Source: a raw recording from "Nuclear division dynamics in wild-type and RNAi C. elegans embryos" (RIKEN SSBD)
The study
A collection of 3D time-lapse recordings of early C. elegans embryos, either wild type (N2) or with one gene silenced by RNAi, made to measure nuclear division dynamics. This is one recording of many and was not chosen for what it shows, so it may be uneventful.

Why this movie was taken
It records one embryo after RNAi of tlk-1 (C07A9.3); the record includes another tlk-1 RNAi embryo and several wild-type embryos. Imaging is label-free DIC, so there is no fluorescent marker and contrast comes from optical differences within the embryo. The six panels are six focal planes of the same embryo, 3.5 µm apart, in reading order (top row left to right, then bottom row); they are not successive times, and a nucleus can pass from one panel to the next. Scale 0.158 µm per pixel. Anterior is not marked. There are 177 frames, 40 s apart, from 0 to 117.3 min; time zero is the start of the recording, and time since fertilisation is not recorded. Each frame was shrunk and divided by its median brightness, so overall brightness changes over time cannot be interpreted. 96 frames are missing and black, leaving about 81 usable; events may fall in the gaps.

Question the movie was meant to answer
In an embryo after tlk-1 RNAi, when and where do nuclei divide, and how do their number, position and timing change over the recording?

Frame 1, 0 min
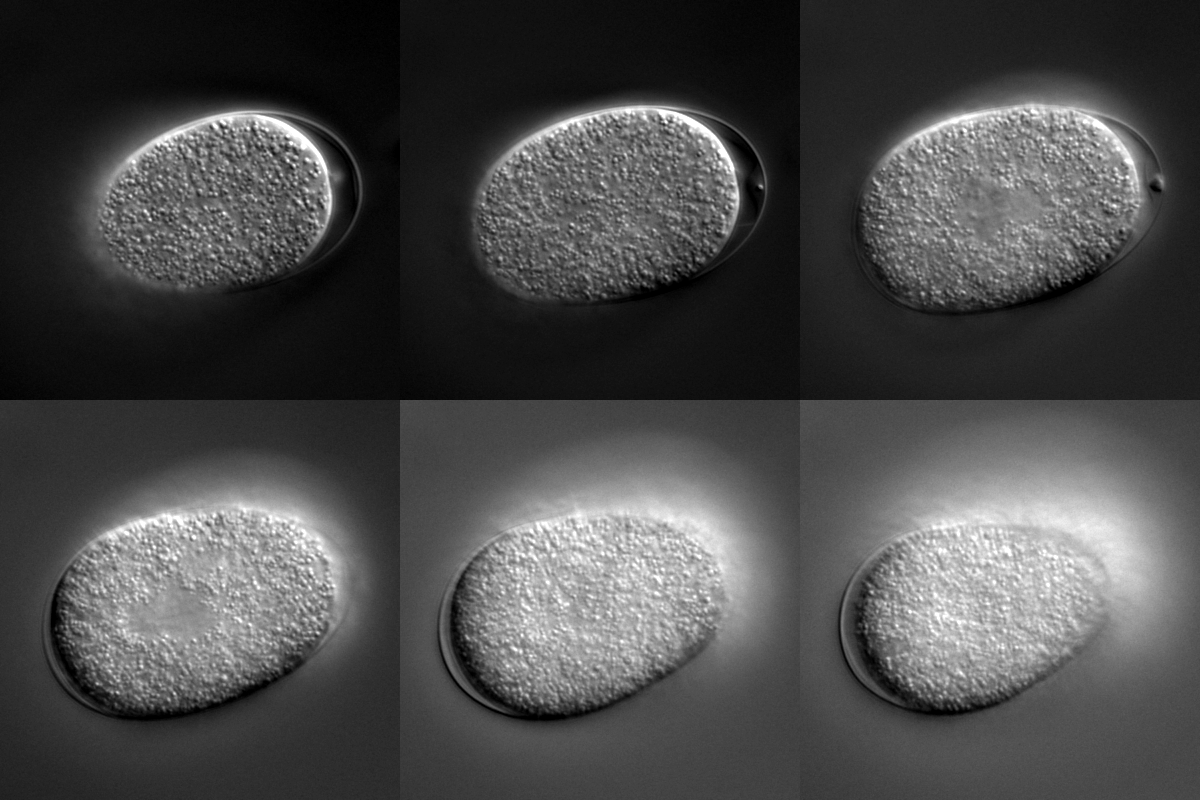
This is a one-cell C. elegans embryo, the zygote P0, inside its eggshell, with its cytoplasm packed with yolk and lipid granules. DIC shows nuclei and spindles by exclusion, as smooth areas that the granules cannot enter. Normally the maternal and paternal pronuclei meet, their envelopes break down, and a spindle forms along the long axis. Cortical pulling forces, stronger at the posterior, then shift it off-centre, so P0 divides into a larger AB and a smaller P1, which cleave on different schedules.

RNAi here targets tlk-1, the Tousled-like kinase. Work elsewhere links it to chromatin assembly and to activation of the Aurora B kinase AIR-2, and its loss to faulty chromosome segregation. The recording asks whether nuclei still divide at the right times and places.

P0 is undivided, with no furrow. The middle planes contain an irregular, granule-poor central area but no crisp, round nucleus, so P0 is probably already in mitosis, after pronuclear envelope breakdown; a nucleus lying between planes is less likely. A small body in the gap beneath the shell at one end is probably a polar body, which would make that end anterior. A single frame cannot show whether tlk-1 depletion has altered anything.

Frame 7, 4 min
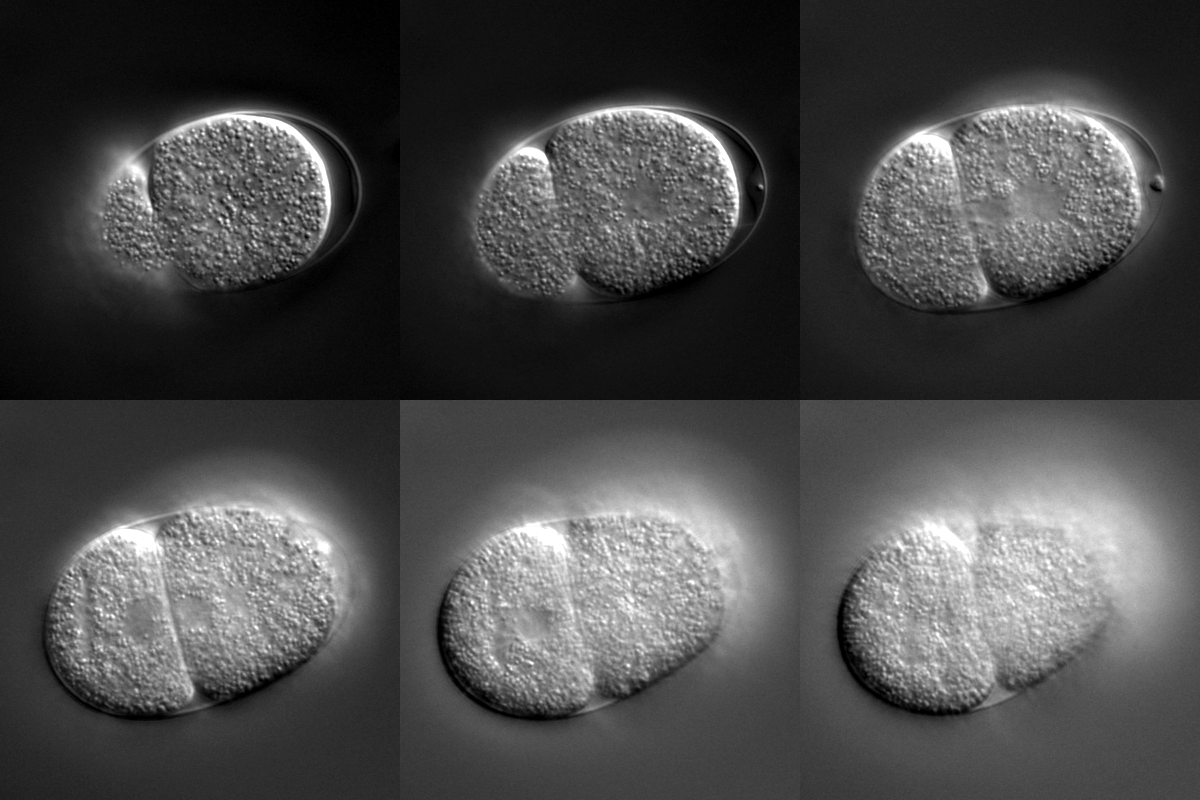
P0 has completed mitosis and cleaved, so it was indeed in division at the start: within 4 minutes a continuous new membrane separates two daughters in every plane. The larger daughter, AB, lies at the polar-body end, supporting that end as anterior, and the smaller P1 lies opposite. Cortical polarity and the off-centre spindle pull therefore still work well enough to give an unequal division, and actomyosin constriction has carried the furrow through.

Both daughters are at mitotic exit. Small smooth areas, the re-forming nuclei, sit close to the new membrane on both sides. Beyond them, AB has a separate, larger clear zone nearer its centre, and P1 a thin clear streak toward its posterior; both are probably the spindle-pole regions, with the posterior one flattened against the cortex. Wild-type embryos recorded in the same way show the same arrangement within a minute or two of cleavage, including in one embryo the streak in P1, because the new nuclei form on the division-plane side of their centrosomes before centring. Nuclei close to the membrane are therefore no sign that tlk-1 loss has left a chromatin bridge, although DIC could not show a thin one.

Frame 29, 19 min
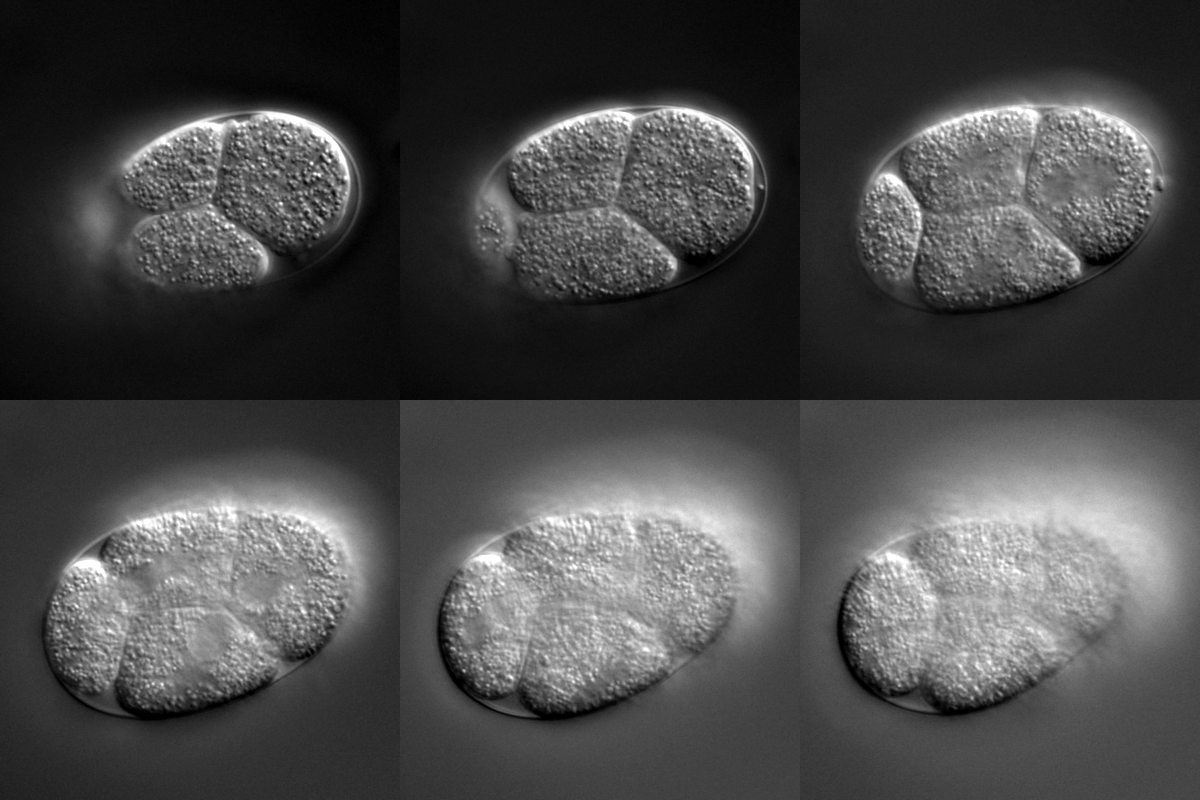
By 19 minutes, AB and P1 have both divided, completing a second round of nuclear division and cytokinesis. In the interval each daughter rebuilt a single round nucleus that moved away from the shared membrane, as centrosomes and microtubules centre it. AB probably entered mitosis first, as in wild type: its clear area had become less sharply bounded by 14 minutes while P1's nucleus was still crisp.

The four cells form a rhombus inside the shell, with ABa beside the polar body, small P2 at the posterior, and ABp and EMS between them. That layout requires different division axes in AB and P1, so polarity and spindle orientation appear preserved. The middle cell with the irregular clear zone reaching toward P2 is probably the newly born EMS, and its neighbour, with a crisper round nucleus, ABp. No gross tlk-1 defect is evident, though subtle missegregation would escape DIC.

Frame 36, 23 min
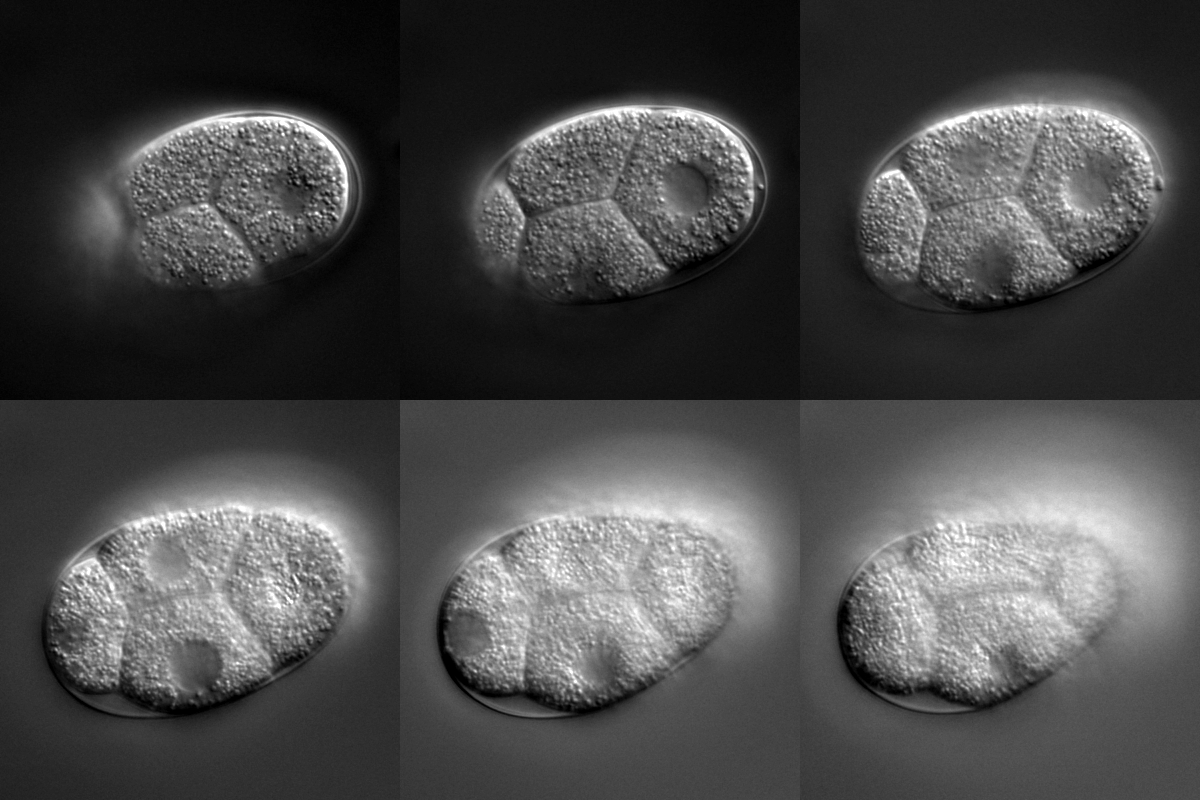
All four cells are now in interphase or early prophase: each has rebuilt one rounded nucleus and none divides in this interval. EMS's irregular clear zone has become a round nucleus, so it has finished mitotic exit. The nuclei of ABa and ABp are larger than those of EMS and P2, as expected if AB divided before P1, which supports the earlier cell identities.

The nuclei are also being repositioned. ABa's moves up one to two focal planes, about 3.5–7 µm; EMS's and P2's stay at about the same depth, so focus drift is not the cause. ABp's nucleus shifts toward the outer cortex and P2's toward the posterior cortex. Centrosomes and microtubules probably move them. The cells also press together, closing the notches beside ABa and ABp as post-cytokinesis rounding relaxes.

Each cell shows one main nucleus and no obvious micronuclei, so a gross tlk-1 segregation failure remains unsupported.

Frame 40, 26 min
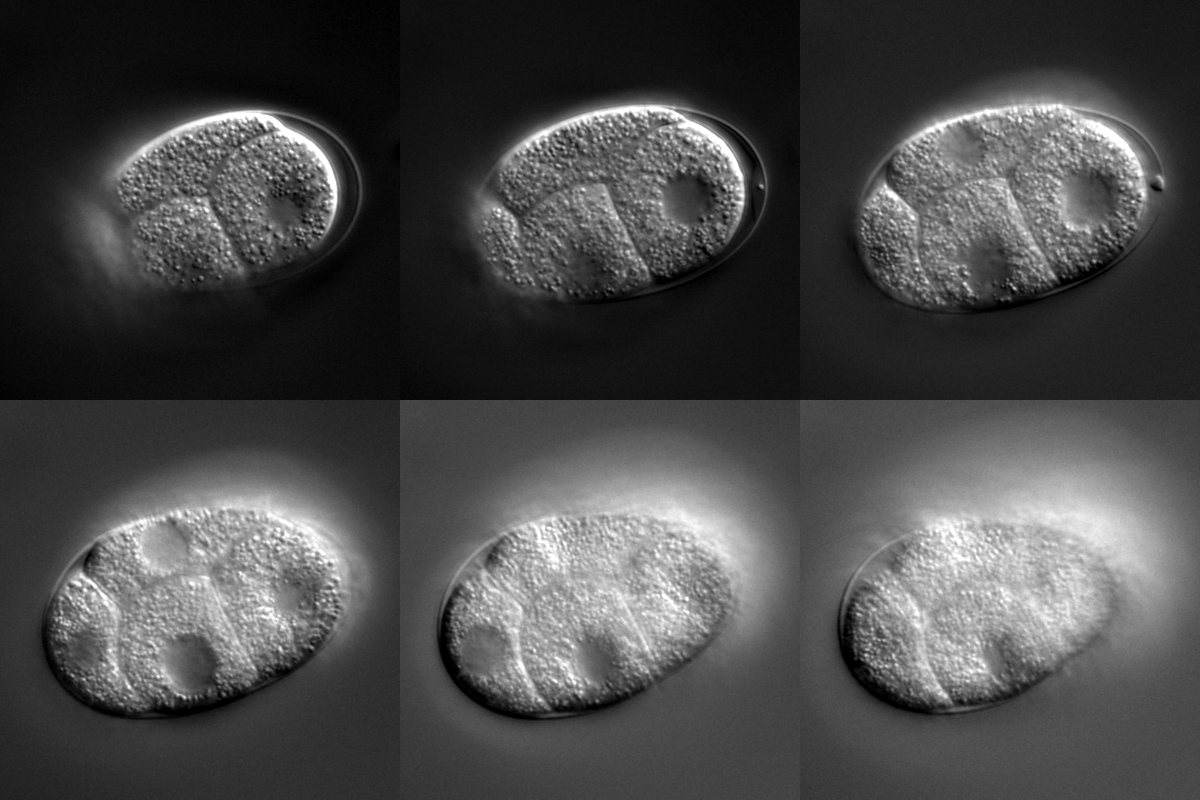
The four cells slide past one another without dividing, and each keeps a single rounded nucleus with its envelope apparently intact. In the upper planes EMS spreads anteriorly over ABa, carrying its boundary from the middle of that side toward the anterior end. ABa pulls back from the shell at the anterior end, opening a gap, and its border with ABp becomes steeper. The ABa–EMS interface is now blurred in the middle planes, probably because it tilts through depth, so I do not read it as a new furrow. Cortical tension, adhesion and confinement by the shell probably drive this shift; some rolling of the embryo could contribute. A wild-type embryo recorded in the same way and the same orientation makes the same shift at the four-cell stage.

P2 flattens against ABp, closing the notch between them. P2's nucleus moves back from the posterior cortex and becomes visible one plane higher, so its earlier posterior shift was not lasting. ABp's nucleus stays large and crisp, consistent with interphase or early prophase. There is still no visible sign of tlk-1 failure, and no cell has clearly entered the next mitosis.

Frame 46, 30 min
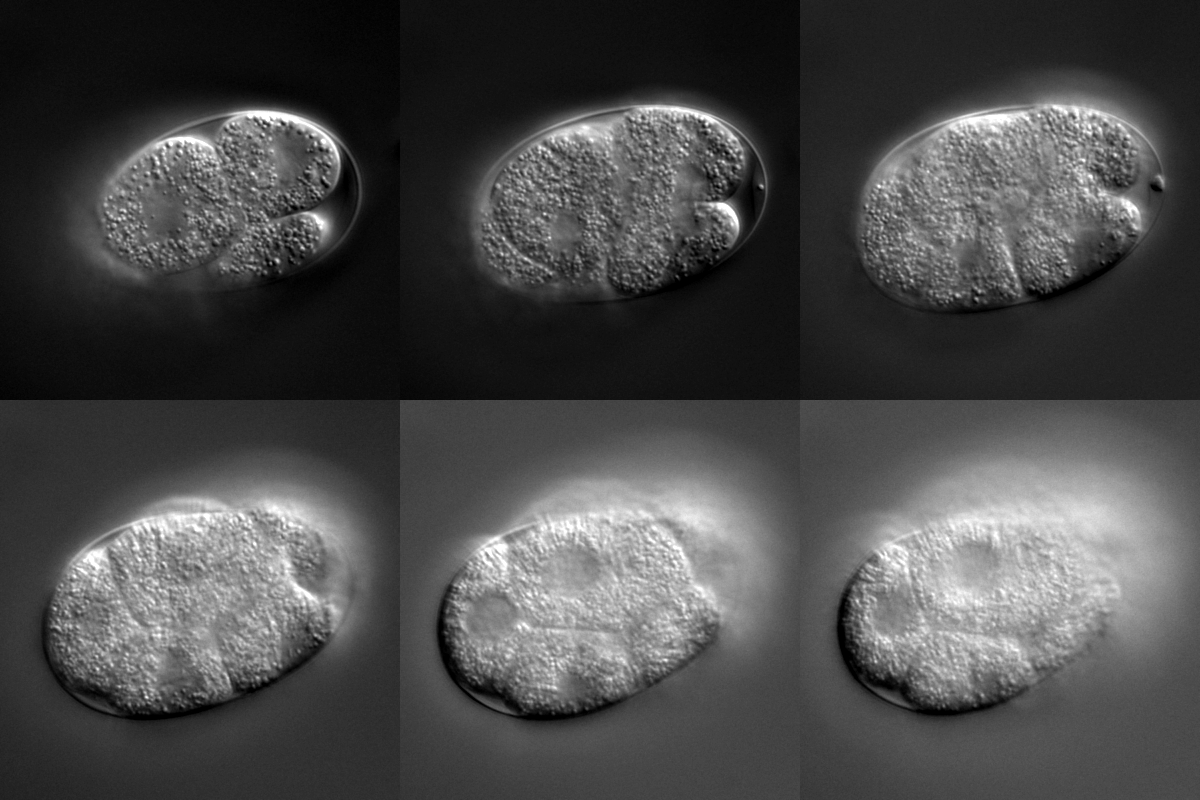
ABa and ABp have gone through their next division nearly together, taking the embryo from four cells to about six. Both nuclei were still round and crisp at 27 min. By 28 min each had shrunk to an irregular clear patch, so the envelopes were breaking down at about the same time. By 30 min a deep furrow at the anterior end separates two rounded ABa daughters. ABp's daughters lie mostly one above the other: one bulges over EMS and P2 in the upper planes, while the other lies beside EMS in the lower planes, each with a pale, probably re-forming nucleus. In wild type these spindles lie roughly left–right and then skew, a pattern this layout fits. Whether both furrows have sealed is unclear.

EMS has not divided. Its nucleus softened slightly at 28 min but is still large and round at 30 min. It now lies in the two deepest planes, about two planes lower than before, probably because the upper ABp daughter has pushed over the cell. P2 also keeps a round nucleus. AB cells therefore divide ahead of EMS and P2, the usual order, with no obvious tlk-1 arrest.

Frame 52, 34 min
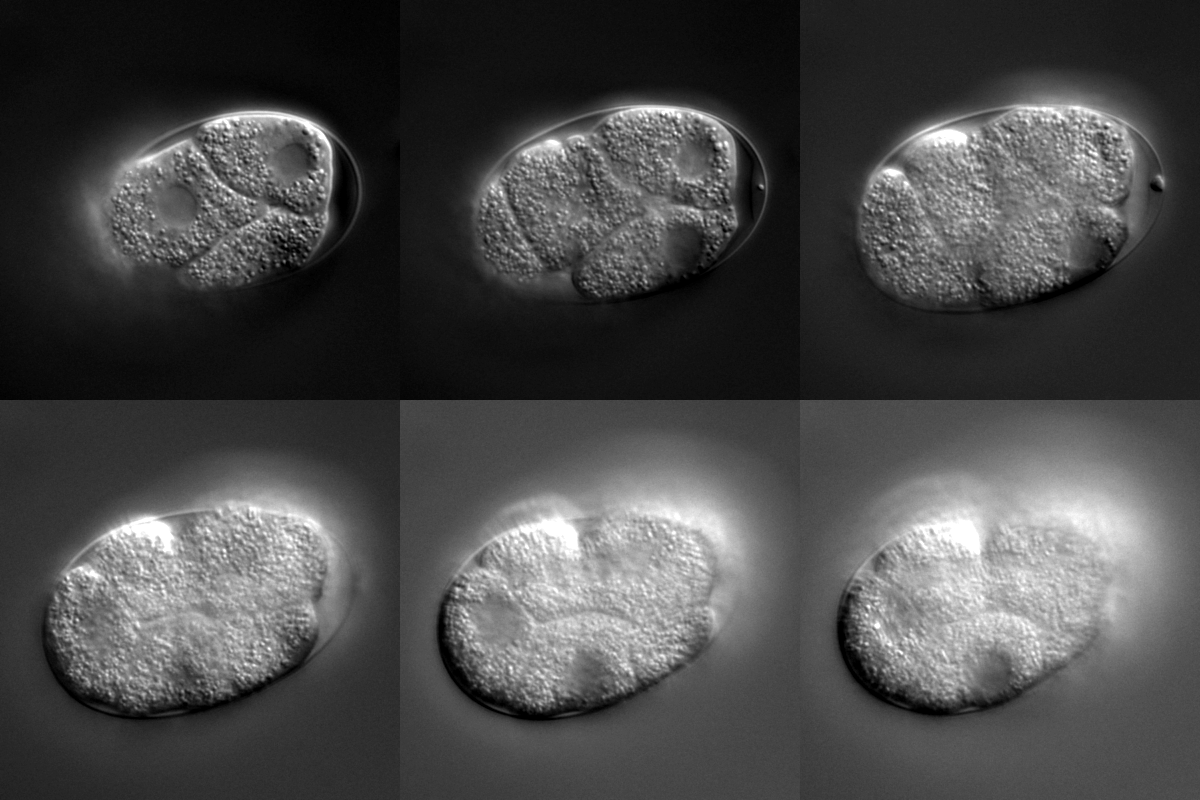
EMS is dividing, about four minutes behind the AB daughters, taking the embryo from six cells toward seven. Its large round nucleus in the lower planes blurs by 31 min and is gone by 33 min, leaving elongated bands along the long axis that are probably a spindle. By 34 min a new furrow notches the middle of the cell's outer side, separating a posterior half beside P2 (future E) from an anterior half (MS). In wild type, Wnt/Src signalling from P2 aligns this spindle, so the axis suggests that it still works. Whether the furrow has sealed is unclear.

All four AB granddaughters have rebuilt single round nuclei, the two ABp ones near opposite ends of the stack, and adhesion presses the ABa pair together, closing their gap. P2 keeps a large nucleus, so the division order still looks normal after tlk-1 RNAi.

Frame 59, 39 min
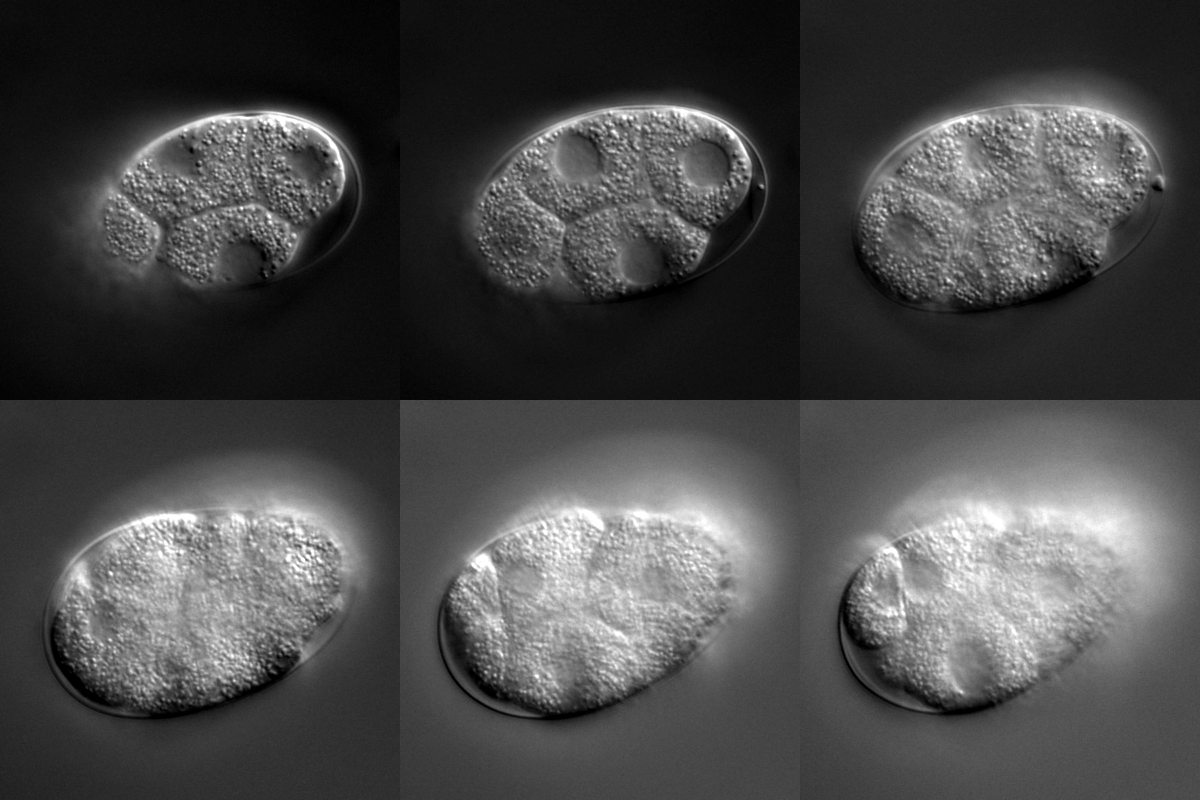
P2 has probably divided, following EMS and bringing the embryo to about eight cells. Its large nucleus, distinct at the posterior end at 34 min, is no longer clear by 36 min. By 39 min a posterior cell has a smaller round nucleus two planes higher, while a separate-looking small cell lies deeper beside E. These are probably C and P3, respectively, made by an unequal division tilted through depth. I cannot follow the membrane between them, so the lower profile could instead be part of one P2-derived cell.

EMS has finished cytokinesis: a continuous boundary separates E from MS by 36 min, and E has rebuilt a round nucleus. The upper ABp daughter moves toward the E/MS side, while one ABa daughter slides posteriorly beneath it. Cortical flow and changing contacts probably drive this, perhaps with some rolling. The AB-lineage nuclei remain rounded, with large, crisp outlines in the upper planes, so these cells are still in interphase or early prophase. The sequence AB, EMS, then probably P2 gives no evidence of a tlk-1 arrest.

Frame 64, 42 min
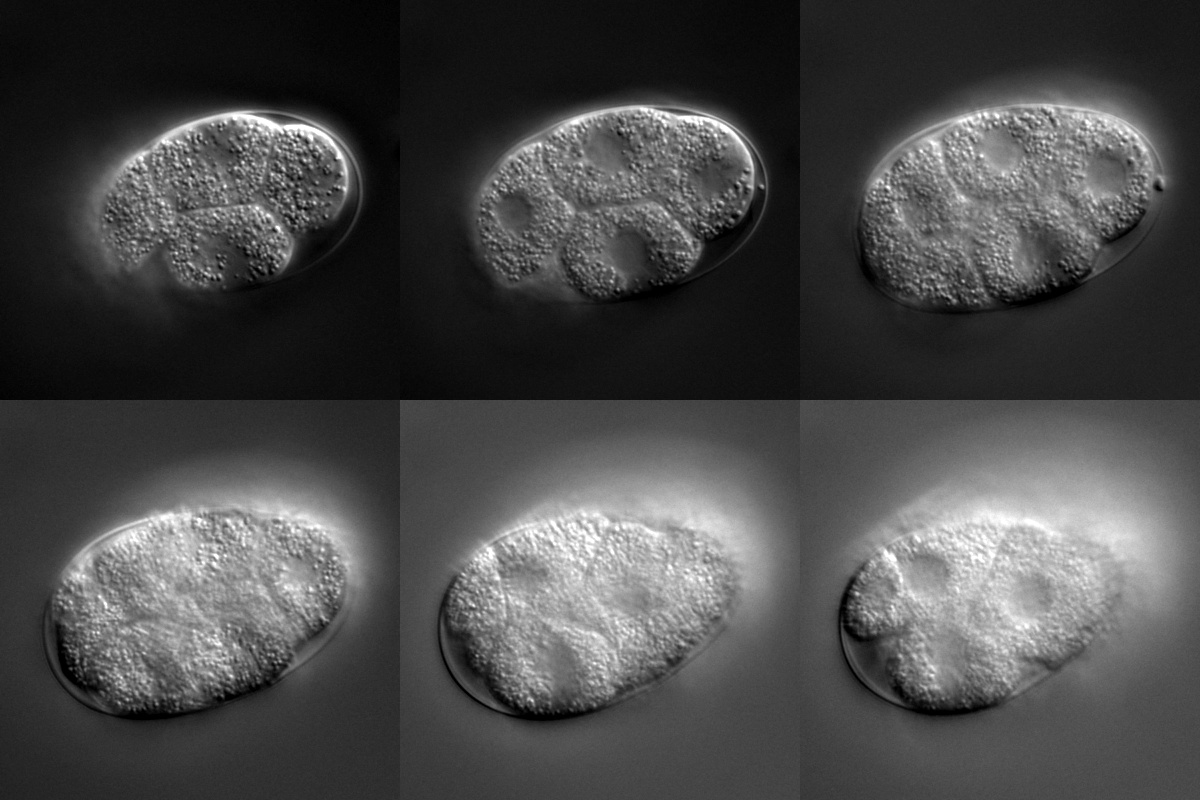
The embryo stays at about eight cells while its AB-lineage cells probably prepare for their next, roughly synchronous mitosis. The three upper AB granddaughters round up, deepening the notch between two of them and drawing the third away from the shell, as rising cortical tension before mitosis would do. Their large nuclei sink about one plane and look less sharply bounded in the second plane. The depth change explains part of this, so I cannot call envelope breakdown, and no new furrow is visible.

Meanwhile C spreads anteriorly and toward the upper planes, pushing its border with the adjacent AB cell forward. C's round nucleus becomes crisp one plane higher, opposite to the AB nuclei, so focus drift cannot explain both movements. Changing adhesion and cortical tension probably drive this shift. In the deepest plane, a notch now sets the small posterior cell apart, strengthening its identification as P3, although its nucleus is unclear. Nuclei in the deeper cells remain rounded, with no visible tlk-1 defect.

